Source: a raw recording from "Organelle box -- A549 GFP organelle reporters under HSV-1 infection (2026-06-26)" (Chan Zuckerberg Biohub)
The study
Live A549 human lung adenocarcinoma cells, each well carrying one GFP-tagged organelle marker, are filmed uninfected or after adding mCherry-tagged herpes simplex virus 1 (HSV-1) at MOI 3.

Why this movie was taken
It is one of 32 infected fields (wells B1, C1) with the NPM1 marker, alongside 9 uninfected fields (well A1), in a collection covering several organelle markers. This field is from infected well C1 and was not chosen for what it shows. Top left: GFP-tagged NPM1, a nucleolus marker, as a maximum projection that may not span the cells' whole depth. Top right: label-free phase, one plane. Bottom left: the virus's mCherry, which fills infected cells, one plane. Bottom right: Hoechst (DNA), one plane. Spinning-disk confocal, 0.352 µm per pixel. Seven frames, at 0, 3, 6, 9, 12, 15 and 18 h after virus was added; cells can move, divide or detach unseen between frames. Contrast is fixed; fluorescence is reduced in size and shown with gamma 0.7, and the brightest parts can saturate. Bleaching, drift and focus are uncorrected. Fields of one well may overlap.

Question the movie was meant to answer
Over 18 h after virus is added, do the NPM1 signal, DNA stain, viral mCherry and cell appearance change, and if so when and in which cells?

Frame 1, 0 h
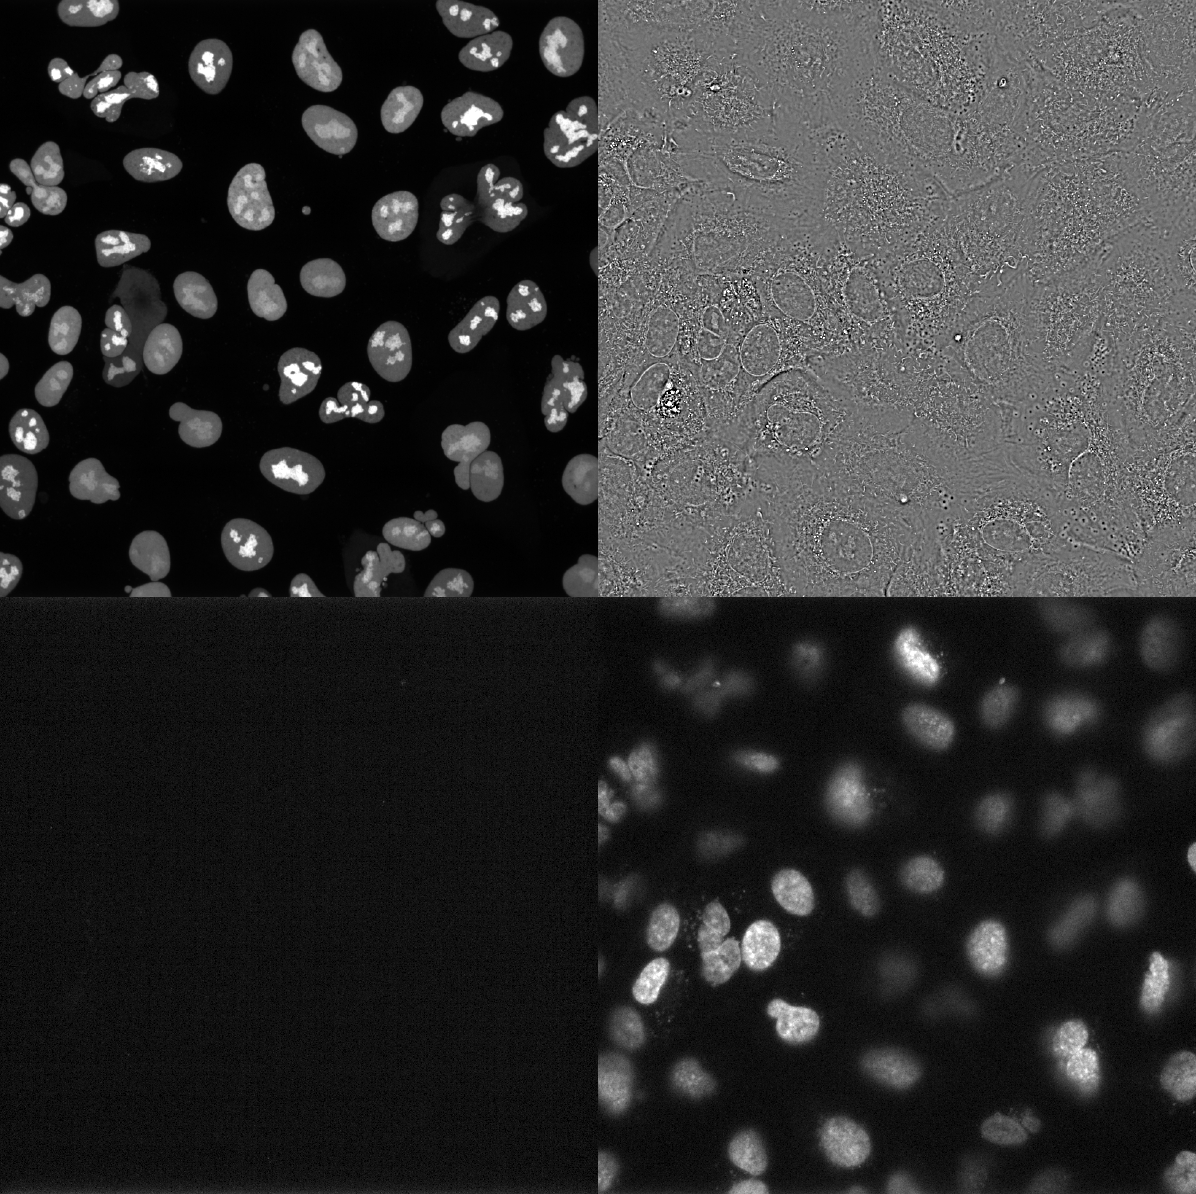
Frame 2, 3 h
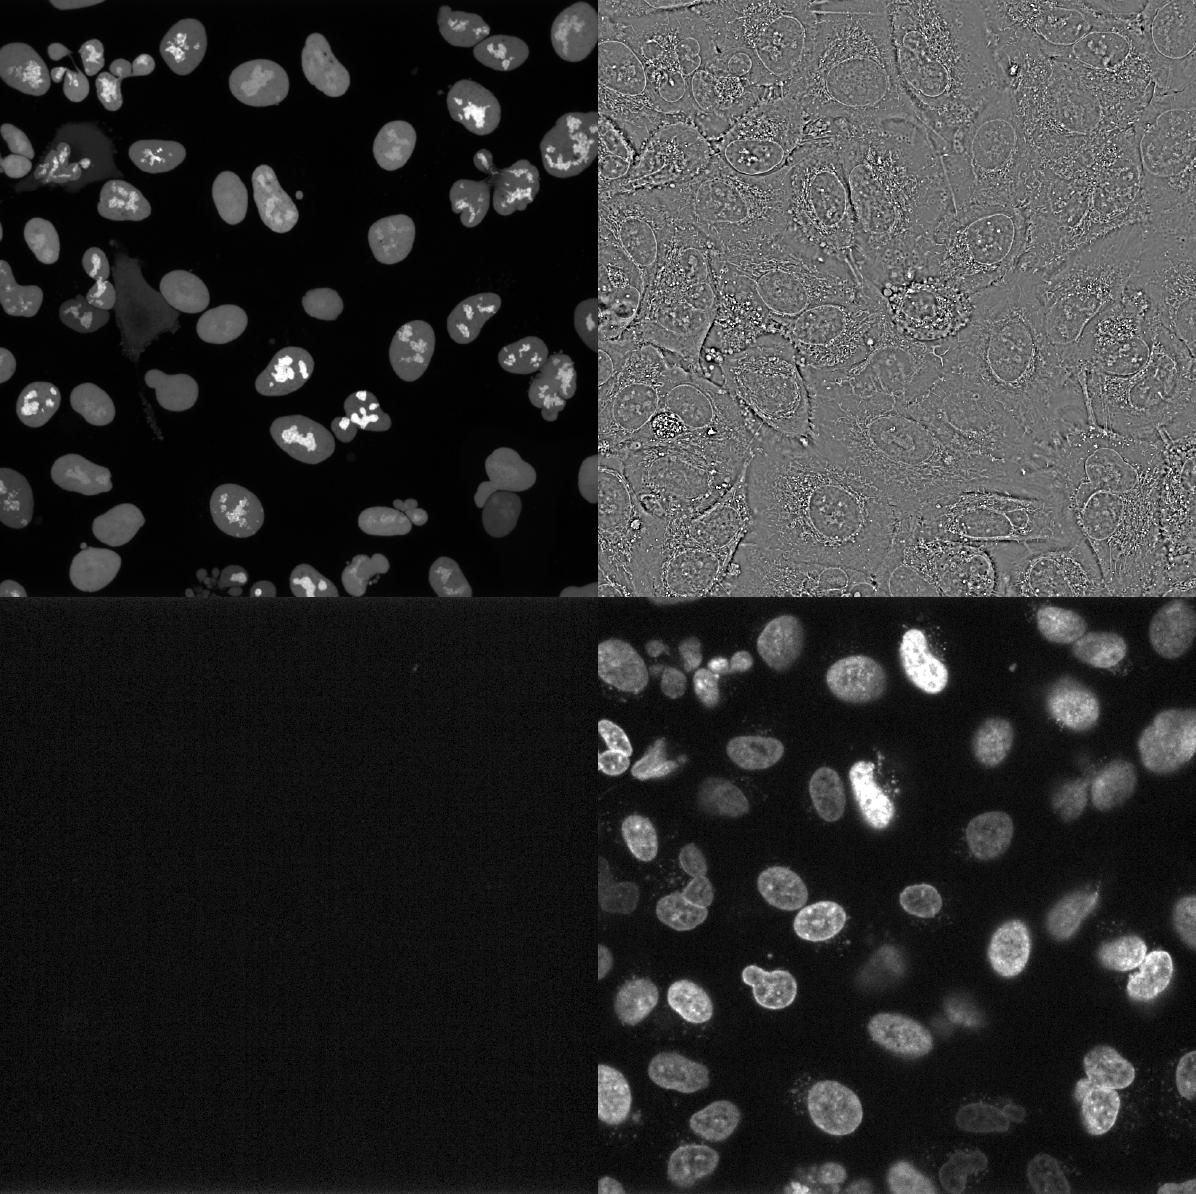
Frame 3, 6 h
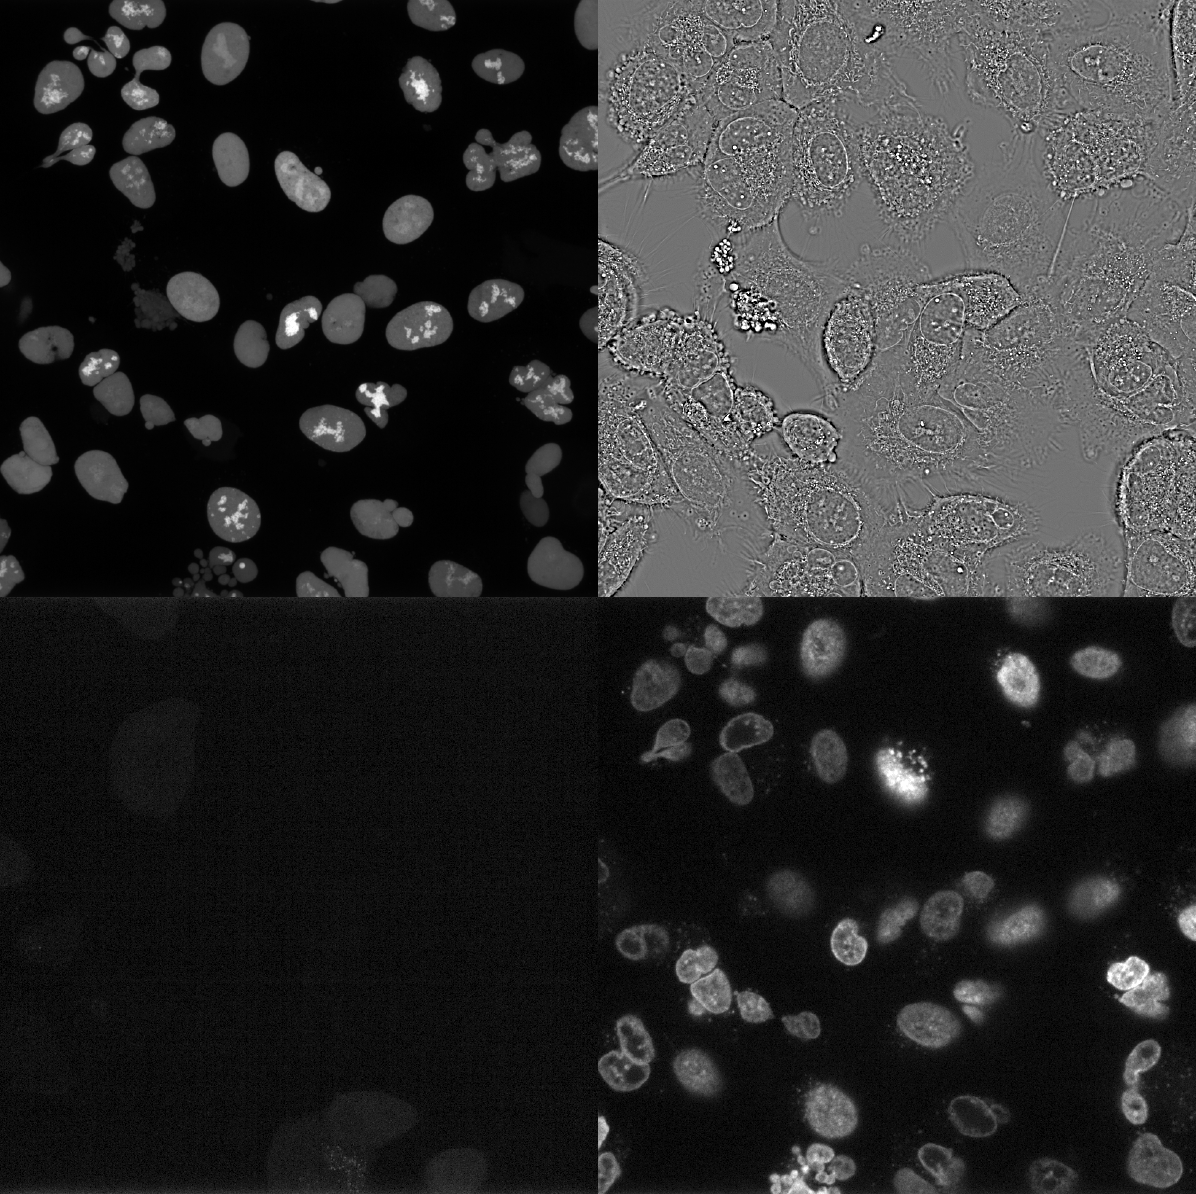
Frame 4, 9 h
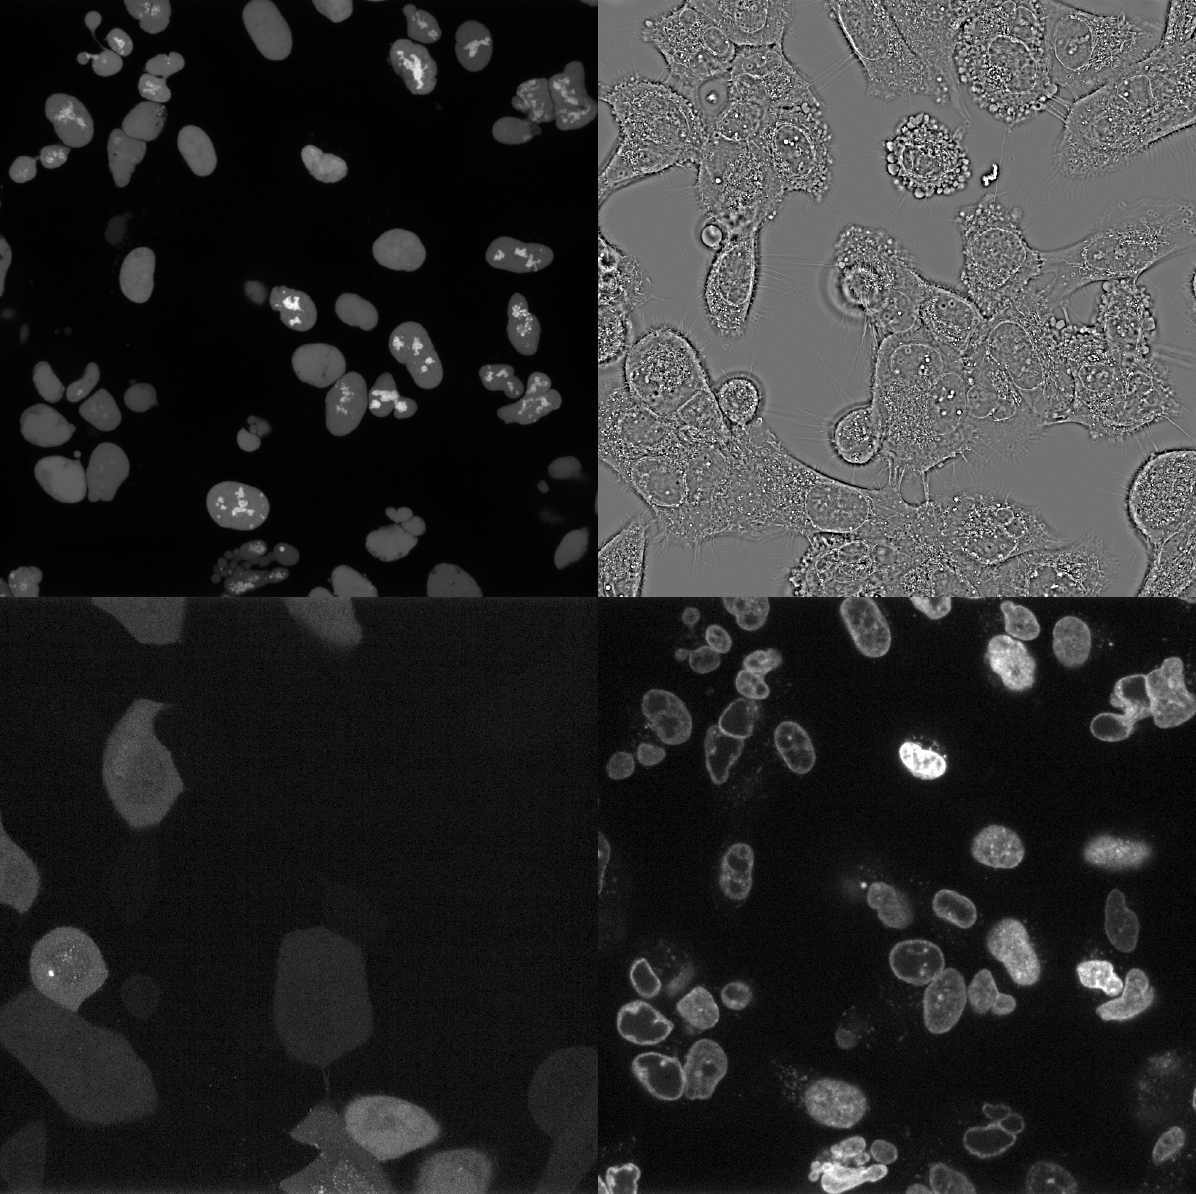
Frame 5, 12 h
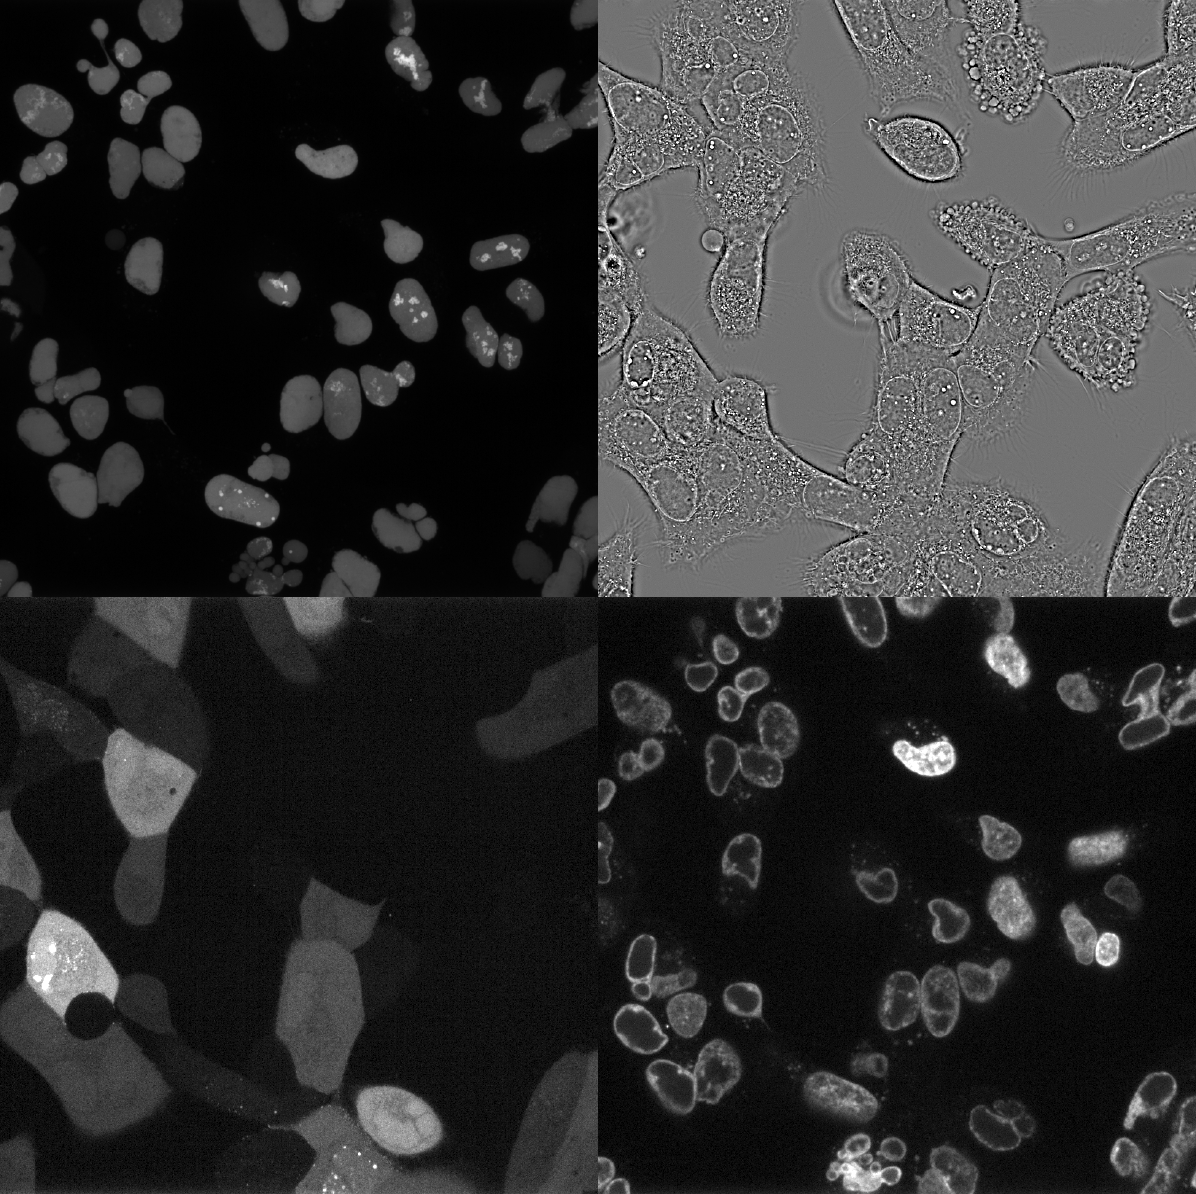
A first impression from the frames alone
Nucleoli loosen within 3 h, before any viral reporter is detectable. Seen: compact NPM1 bodies become dimmer and more fragmented or even by 3 h, while mCherry is still at background. By the notes' measurements, nearly even nuclei rise from about 2% to nearly a fifth at 3 h and about a third at 6 h, when only about 8% have mCherry. Mean nuclear NPM1 falls about 23%, against 3-7% in uninfected fields. Known: HSV-1 redistributes NPM1, with UL24 involved in other work. Inference: incoming tegument or immediate-early proteins, or an rRNA-synthesis stress response, may disturb the granular component before chromatin is displaced. A response in cells that are not productively infected is also possible, although about 91% of nuclei later become positive. Inoculum handling is the main alternative, because only one uninfected well was compared.

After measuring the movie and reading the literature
Nucleoli loosen hours before the viral signal appears
Within three hours of adding herpes virus, 35 of 53 followed cell nuclei (and none of 37 uninfected ones) lost both overall brightness and nucleolar concentration of a tagged nucleolus protein, before the virus's own red marker could be seen, though no sham-treated well exists to prove that infection itself is the cause.

Nucleophosmin (NPM1) normally fills the outer, granular part of the nucleolus. In this field its compact bright bodies at 0 h are dimmer, grainier or nearly absent in many nuclei by 3 h. Uninfected nucleoli stay compact; an infected field from another well changes too.

The decisive test, mock or UV-inactivated inoculum, is missing from this dataset, and there is only one uninfected well. What is seen is an association with two infected wells.

I followed nuclei from 0 to 3 h. Of 53 in three infected fields, 41 dimmed and 40 lost nucleolar concentration beyond the controls' 5th percentile; 35 did both, against 0 of 37 controls. Thirteen became nearly even, against none. Six infected nuclei went the other way, and 13 of 31 strongly contrasted ones did not become clearly grainier. Among all segmented nuclei, even ones rose from 12/127 to 39/125, while no infected nucleus exceeded the uninfected mCherry range at 3 h; 13/124 were positive at 6 h. DNA-stain texture in this movie changed only at 12 h.

Focus does not explain it: nuclear edges stayed sharp and blurring lowered graininess. A projection could distort totals, but a toy model moving conserved NPM1 out of nucleoli raises the nucleoplasm, whereas it fell 9%. Some signal loss is therefore likely, though nuclear height is unmeasured. Infected wells were already slightly grainier at 0 h, so onset may precede the first frame.

An early virus-dependent nucleolar stress is the best explanation (about 65%). Nuclei turning mCherry-positive lost more nucleolar signal than those staying negative (0.59, n=21, vs 0.86, n=27). Against it, mCherry-negative nuclei are also altered at 12 h, evenness at 6 h is unrelated to mCherry, and the 3 h state did not predict later mCherry in a weak test. A well-wide inoculum effect remains (about 22%). A grainy-then-smooth sequence appears between groups but was not seen within followed cells.

Mechanism is untested. The virus changes host transcription by 2-3 h and its ICP22 inhibits CDK9; CDK9 inhibitors disperse nucleolin in 2-3 h. UL24 disperses NPM1 but is described as late.

The nearest paper opened (PMC3019417) establishes NPM1 redistribution. What is left is its live, same-cell timing ahead of a reporter, not found in ten searches; the 2011 Virology paper could not be checked. Mock, UV-inactivated, UL24-null and ICP22-null inocula imaged every 15 min would decide.

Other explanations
(1) Inoculum, medium change or a soluble factor acting on the whole well: about 22%. For: mCherry-negative nuclei in infected wells are also altered (12 h mean 0.198, n=26, vs control 0.343, n=84); one control well with unrecorded mock handling. Against: no recovery over 18 h; larger loss in nuclei turning mCherry-positive. (2) Well or clone difference: about 6%; explains at most the small 0 h offset. Against: same-cell changes, two wells, matched-start subset, and B1_6 at control-like density (27 vs 22 nuclei). (3) Focus or projection: about 4%. Against: unchanged edges, blur test. In a toy projection with total NPM1 conserved, moving up to 60% of the nucleolar excess lowers the mean only to 0.92 and RAISES nucleoplasm to 1.16, unlike the measured 0.77 and 0.91; a change in nuclear height or in captured depth is not tested. (4) Bleaching or phototoxicity alone: about 3%; controls lose only 5% by 3 h and keep texture, assuming equal exposure. From 3 to 6 h mean GFP fell about equally in both groups (about 10%), so dimming in that step is not virus-specific; excess fraction fell only in infected fields.

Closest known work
Nearest opened: PMC3019417 (read in full, a meeting abstract): HSV-1 redistributes B23/NPM1; UL24 involved and sufficient. Same: NPM1 leaves nucleoli. Left as new: live same-cell change by 3 h, ahead of a reporter, with dimming and graininess. Its full paper (Lymberopoulos 2011, Virology) was seen only in reference lists, so its time course is unchecked. PMC9412354 (passages read): KSHV, fixed cells; summarises HSV-1 NPM1 redistribution as dependent on late UL24. PMC10535440 (passages read): nucleolin dispersal at 18 h, Vero. PMC10723795 (passages read): CDK9 inhibitors disintegrate the granular component, eGFP-nucleolin dispersed in 2-3 h; drug, not virus. PMC8473234 (passages read): review, Pol II changes by 2-3 h, ICP22-CDK9; no nucleolar shape in passages read. PMC7925104 (passages read): vhs degrades about 26% of mRNA per hour by 2 h. PMC5722503 (passages read): Pol I inhibition lowers HSV-1 ICP0; reverse direction. PMC5133708 (abstract only): NPM1 release is a general stress sign.

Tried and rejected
Defocus (blur test), saturation, bleaching alone and density rejected. Conserved release seen through a projection: toy model does not reproduce the dimming. Tracking error: restricting to pairs with area change under about 20% gave the same medians (mean 0.76, n=38, vs 0.95, n=31); tracks were matched automatically and only 24 crops of two movies were viewed. Piece counts and outline complexity changed little, so 'fragmented' rests on granularity, perimeter-to-area (1.09 vs 0.94) and viewed crops. Prediction of later mCherry found nothing, but is underpowered. The within-cell grainy-to-smooth test did not support that step.

